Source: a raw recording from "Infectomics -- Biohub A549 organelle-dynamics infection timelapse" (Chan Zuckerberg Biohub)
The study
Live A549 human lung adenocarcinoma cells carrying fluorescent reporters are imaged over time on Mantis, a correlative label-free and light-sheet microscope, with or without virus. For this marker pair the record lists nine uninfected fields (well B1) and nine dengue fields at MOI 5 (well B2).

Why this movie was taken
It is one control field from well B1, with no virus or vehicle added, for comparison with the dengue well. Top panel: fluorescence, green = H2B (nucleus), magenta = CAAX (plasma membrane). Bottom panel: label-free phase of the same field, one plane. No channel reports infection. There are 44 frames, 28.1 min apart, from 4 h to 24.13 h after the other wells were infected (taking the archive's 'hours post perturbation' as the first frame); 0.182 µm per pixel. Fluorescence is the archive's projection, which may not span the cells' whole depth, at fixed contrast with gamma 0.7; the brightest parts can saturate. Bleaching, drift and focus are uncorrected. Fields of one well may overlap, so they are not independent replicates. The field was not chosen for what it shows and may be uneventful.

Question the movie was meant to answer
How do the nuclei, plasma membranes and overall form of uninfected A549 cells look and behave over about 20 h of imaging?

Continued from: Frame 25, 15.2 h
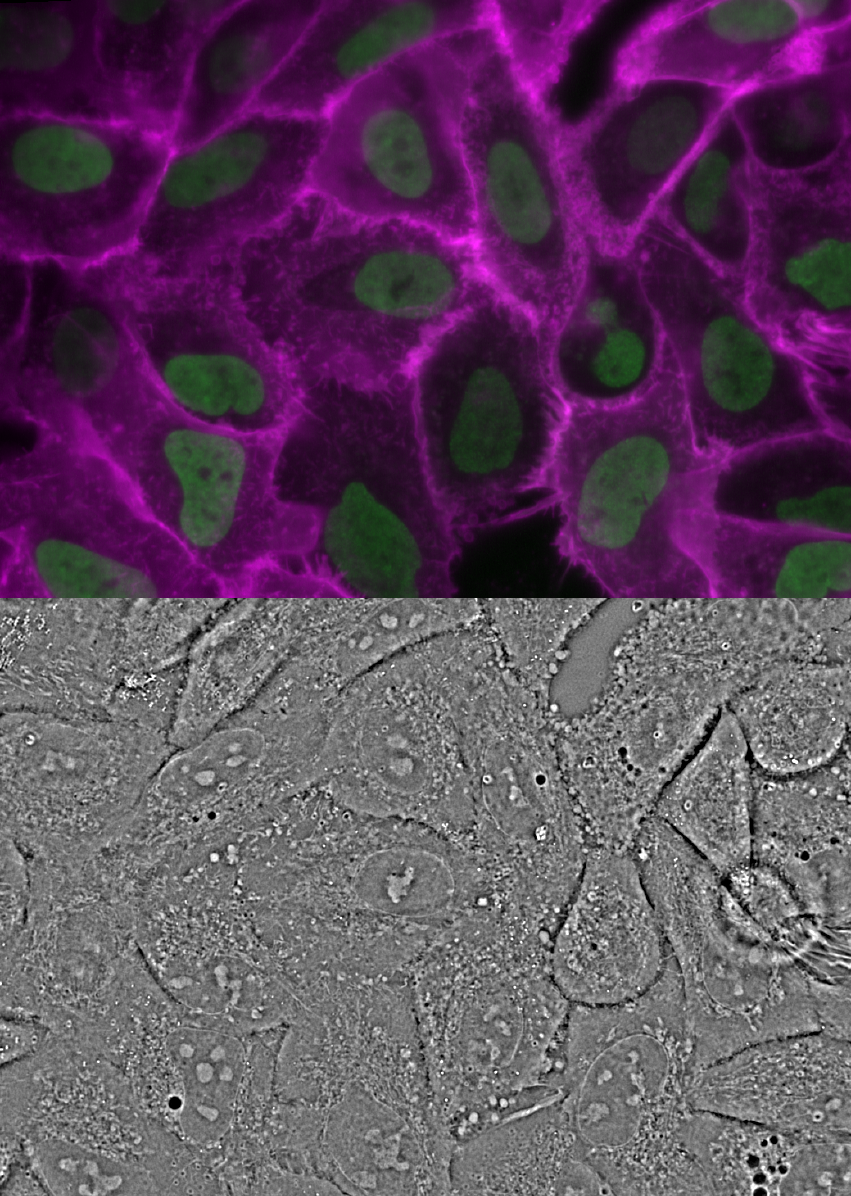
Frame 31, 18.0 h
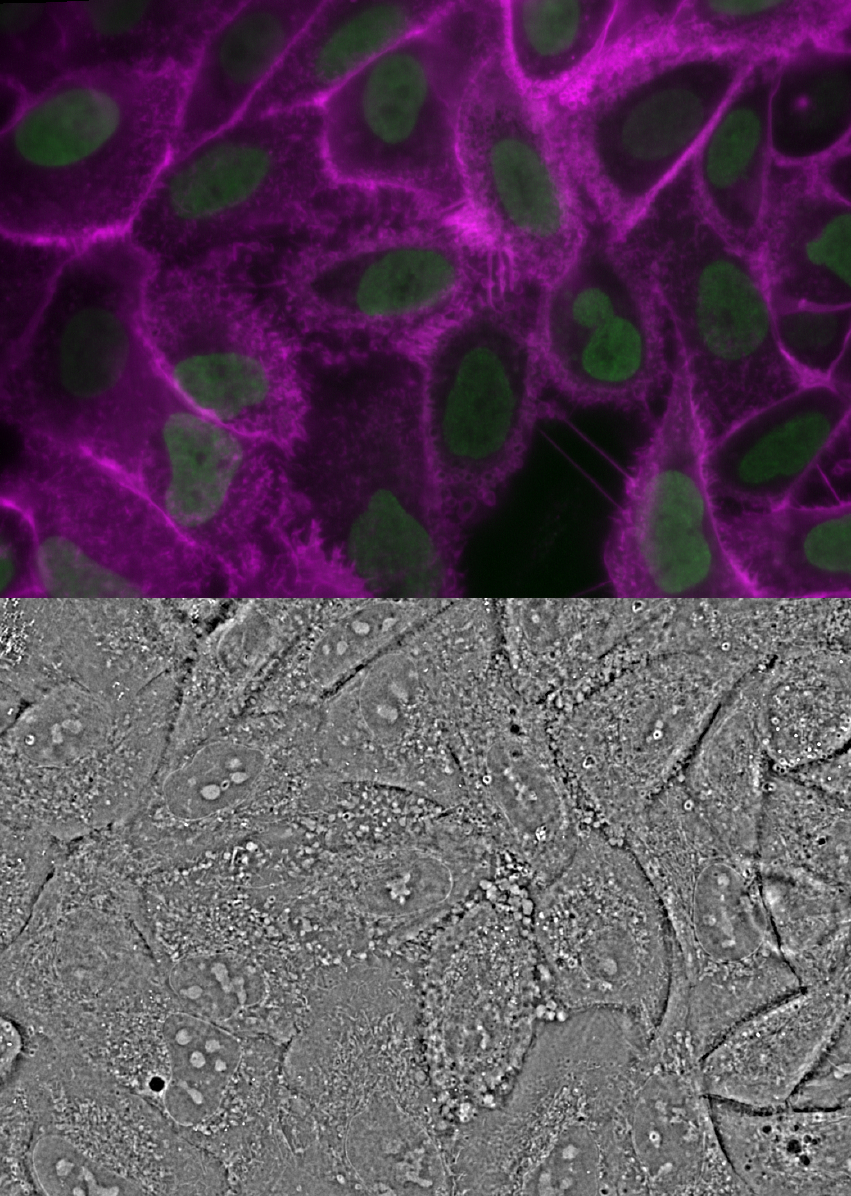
The sheet has closed its upper bare area by 18.0 h. The space narrows gradually to a slit at 17.6 h, then neighbouring margins meet along a CAAX-rich border, and one cell's nucleus enters from the top edge. Spreading and migration, rather than a division there, account for the closure.

Below, the right-hand cell pulls away and tapers into a teardrop as its nucleus elongates and becomes indented. From 15.7 h taut CAAX threads span the widening space, probably adhesive tethers or retraction fibres. Phase now shows a textured sheet with an arched edge and apparent nucleoli there, so a reporter-poor cell probably occupies much of this CAAX-poor space.

The rounded cell at the right edge becomes two adjoining bodies by 15.7 h, one holding a small, compact, faint H2B mass, then flattens by 16.2 h; that mass has enlarged into an oval nucleus by 18.0 h. This favours division of a low-reporter cell, though the second chromosome set is not seen.

Central cells now carry round bodies along their borders in phase, and CAAX outlines some beside the low-reporter cell as rings, so many are probably membrane blebs. The bilobed nucleus's smaller lobe reappears against the larger one, supporting the focus explanation for its dimming.

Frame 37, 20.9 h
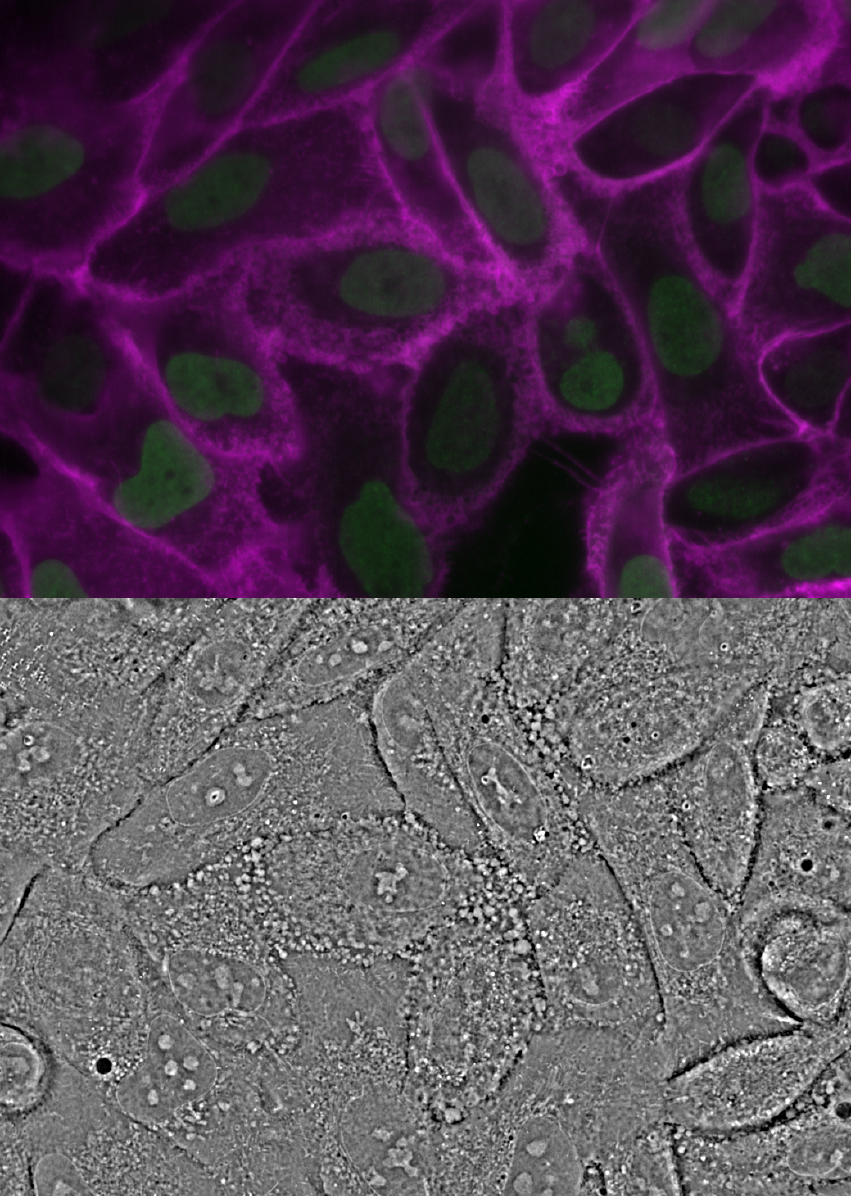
The crowded sheet is still dividing and still mobile. At the upper right, beside the field edge, a low-reporter cell rounds to a sphere by 19.9 h, and by 20.4 h it is two bodies, each with its own small, compact, faint H2B mass. By 20.9 h both masses are larger and sit in separate CAAX-bounded compartments, so a division was completed here.

Below it, another low-reporter cell, at the site of the earlier rounding, lifts by 19.5–19.9 h and stays raised. Its faint H2B remains an oval, uncondensed nucleus throughout, so this is not mitosis; contraction or weakened adhesion fits better.

The teardrop cell at lower right retracts its long upper tail between 18.5 and 19.0 h, then carries its nucleus about 11 µm toward the field's lower edge by 19.9 h, beyond the drift, probably by releasing adhesions and contracting. Phase beside it shows a nucleus with nucleoli, strengthening the reading of a reporter-poor cell in the CAAX-poor space.

From 19.9 h some borders near the centre look smoother and CAAX-rich, partly from a focus shift, while round bleb-like bodies still line them in phase. The cell that long flanked the bare area draws into a lens shape. The bilobed nucleus's smaller lobe again dims and looks detached; a bridge out of focus remains possible.

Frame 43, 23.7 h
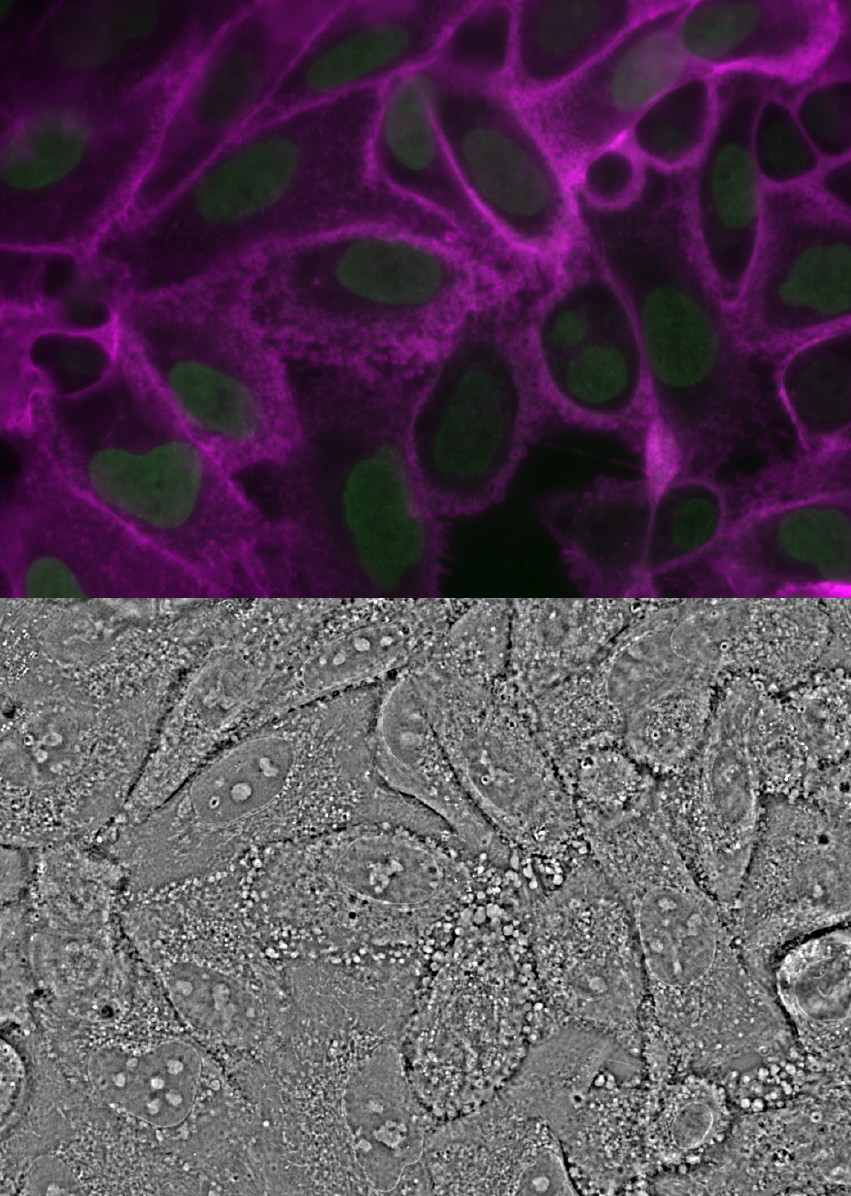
The crowded sheet is still proliferating. At the left, a low-reporter cell rounds by 21.8 h with faint but clearly clumped, condensed H2B, is compact by 22.3 h and becomes two adjoining bodies by 22.7 h. By 23.2–23.7 h each CAAX-bounded compartment holds its own H2B mass, which establishes the division.

The lens-shaped upper-right cell, the one that had blebbed beside the bare area, also rounds by 22.3–22.7 h and forms two unequal compartments by 23.2 h. Its nucleus, a plain oval at 21.8 h, is largely lost from the projection during rounding, and a compact mass that enlarges by 23.7 h returns in the larger compartment only. Division is likely, so its earlier narrowing was probably pre-mitotic retraction, but the second chromosome set is not seen.

At lower right, the spindle-shaped cell shortens and its oval nucleus becomes smaller, rounder and off-centre as phase shows blebbing. H2B never condenses, so contraction fits and division is unlikely; early injury is possible. Phase shows its granular cytoplasm continuing under the CAAX-rich tail left as the former teardrop cell's nucleus leaves the field, so the dim compartment beside it is probably the same cell.

The right-edge cell has stayed raised for about four hours with an uncondensed nucleus, which excludes mitotic arrest. In other cells partial loss of adhesion makes interphase cells round (PMC10165398), and that fits here. The bilobed nucleus's smaller body stays rounded and apparently separate, consistent with a large micronucleus, though a hidden bridge remains possible.

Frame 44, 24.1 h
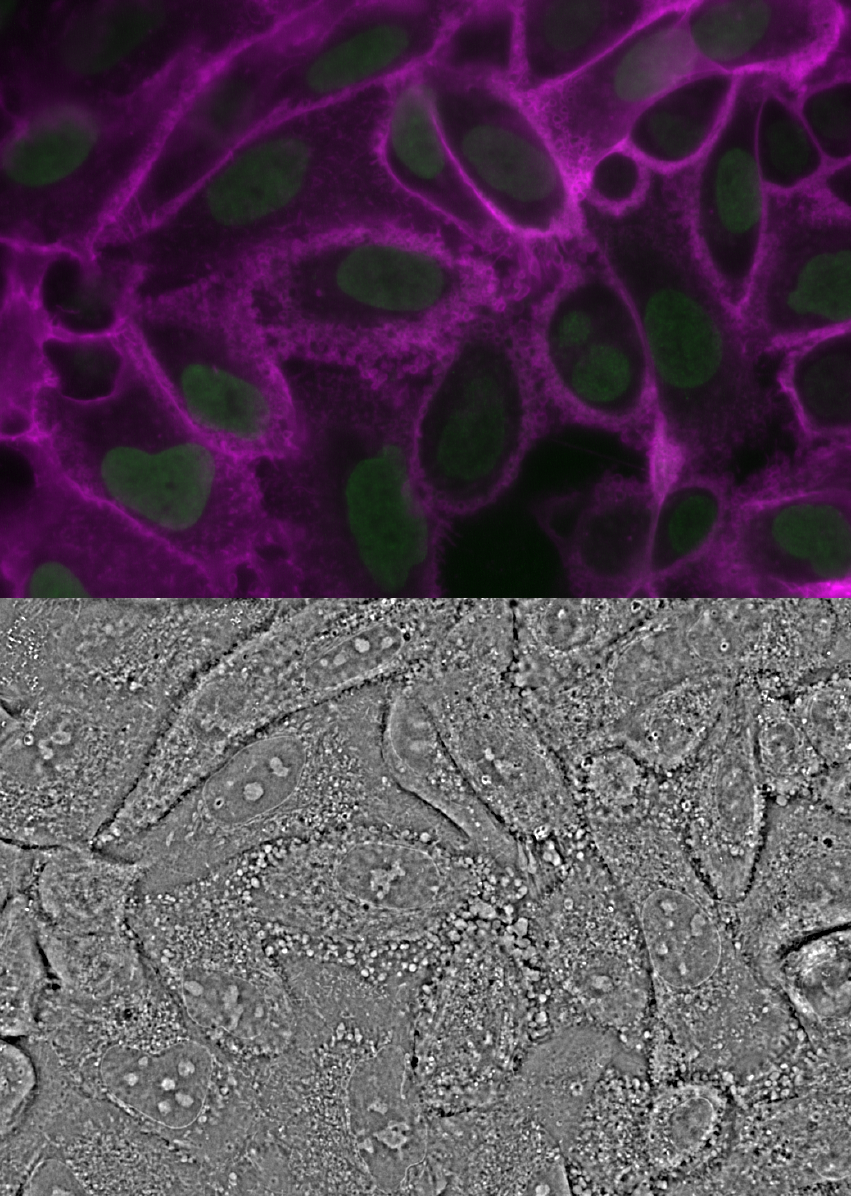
The sheet ends the recording with its late dividers re-entering a spread, adherent state. At the left, the two low-reporter compartments enlarge or become more angular along a straight CAAX-rich border, and phase shows them flattened side by side with a faint H2B nucleus in each. These are post-mitotic sisters re-forming adhesions, though abscission is unresolved. At upper right, the larger compartment lengthens into an oval and its H2B body keeps enlarging, while its small partner stays round in both CAAX and phase and shows no H2B body. Focal height alone therefore explains their inequality less well; unequal division, delayed spreading or a large bleb remain possible.

At lower right, the rounded cell keeps an oval, uncondensed nucleus with a sharp outline in phase, which favours contraction over mitosis. The right-edge cell stays raised around an intact interphase nucleus, and the bilobed nucleus keeps its two bodies.

Without virus, then, this field shows proliferation, migration and gap closure, but also persistent blebbing, rounding and an abnormal nucleus; none of these alone would indicate dengue infection.

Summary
These A549 cells form a flat epithelial sheet whose actin-driven lamellae spread, overlap and retract, while adhesion and contractility let cells crawl, round up, divide and respread. One cell goes from compact chromatin at 5.9 h to two chromatin masses in CAAX-bounded daughters at 6.3 h; both have interphase-like nuclei by 7.7 h. A second has condensed chromosomes at 8.2 h and two masses by 8.7 h. Two low-reporter cells also divide, with faint but readable H2B: one at the right edge (round at 19.9 h, two masses at 20.4 h) and one at the left (condensed at 21.8 h, a mass in each daughter by 23.2–23.7 h). Two more divisions are probable, near 15.2–15.7 h and 22.3–23.2 h, with only one daughter nucleus seen in each. Meanwhile, spreading and migration narrow the upper bare area, which closes by 18.0 h. Lower cells part from 14.3 h, leaving CAAX threads over a space that phase shows is largely occupied by a reporter-poor cell. Interphase nuclei turn and indent, one reversibly, probably under cytoskeletal force. By 24.1 h late dividers are flattening in a more crowded sheet beside cells that stay raised with uncondensed nuclei. H2B falls to about a fifth and CAAX to about a third of its starting mean, smoothly and in other fields of the well too, which fits bleaching better than biological loss.

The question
The movie answers this partly. Most uninfected cells keep smooth, oval nuclei with diffuse H2B and nucleoli (4.0, 12.4 and 24.1 h). Their CAAX-marked margins change from broad, fringed overlaps to closer, narrower borders, although ruffles and threads persist (4.0, 18.0 h). Phase shows mainly spread, mobile cells with transient mitotic rounding; 5.9–7.7 h gives the clearest division, and chromosome separation there and near 8.2–8.7 h fits within one 28-min interval. Blebbing, prolonged rounding without chromatin condensation and one multi-part nucleus also occur without virus. Stage drift adds small shared shifts that are not migration. Dimming limits late comparisons of reporter intensity, low expression and the limited projection hide some chromosomes and borders, and one field cannot give the well's division rate or frequency of abnormalities. It also cannot show what dengue changes.

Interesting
1. One cell keeps a large and a smaller H2B body from 5.9 to 24.1 h, joined at first and apparently separate late: the H2B dip between them is shallow early and falls to about a third of the smaller body's level after 21.8 h. Stable lobulation or a large micronucleus could follow faulty chromosome segregation. Persistence is certain; complete separation is not. Confocal stacks with lamin staining and centromere FISH would test for a bridge and chromosome content.

2. The late upper-right compartments remain unequal at 24.1 h. The larger regains a compact H2B body that enlarges from 23.2 h; the smaller stays round and shows none. Unequal division, delayed respreading or a large bleb are possible; my confidence is low. The same cell had blebbed beside the bare area from 7.7 h, long before it rounded. Longer volumetric imaging with a DNA dye would show whether the small part holds a nucleus.

3. Round phase bodies crowd the borders of central interphase cells by 18.0 h and remain at 24.1 h. Counts of such bright bodies rise three- to fourfold here but only about 1.5-fold in two other control fields, and rising phase contrast may inflate them. CAAX outlines some as rings, so membrane blebs are favoured over lipid droplets, perhaps reflecting crowding or light stress. Their accumulation is fairly clear, their cause unknown. Lipid and lysosome dyes, actin imaging and unilluminated controls would distinguish these.

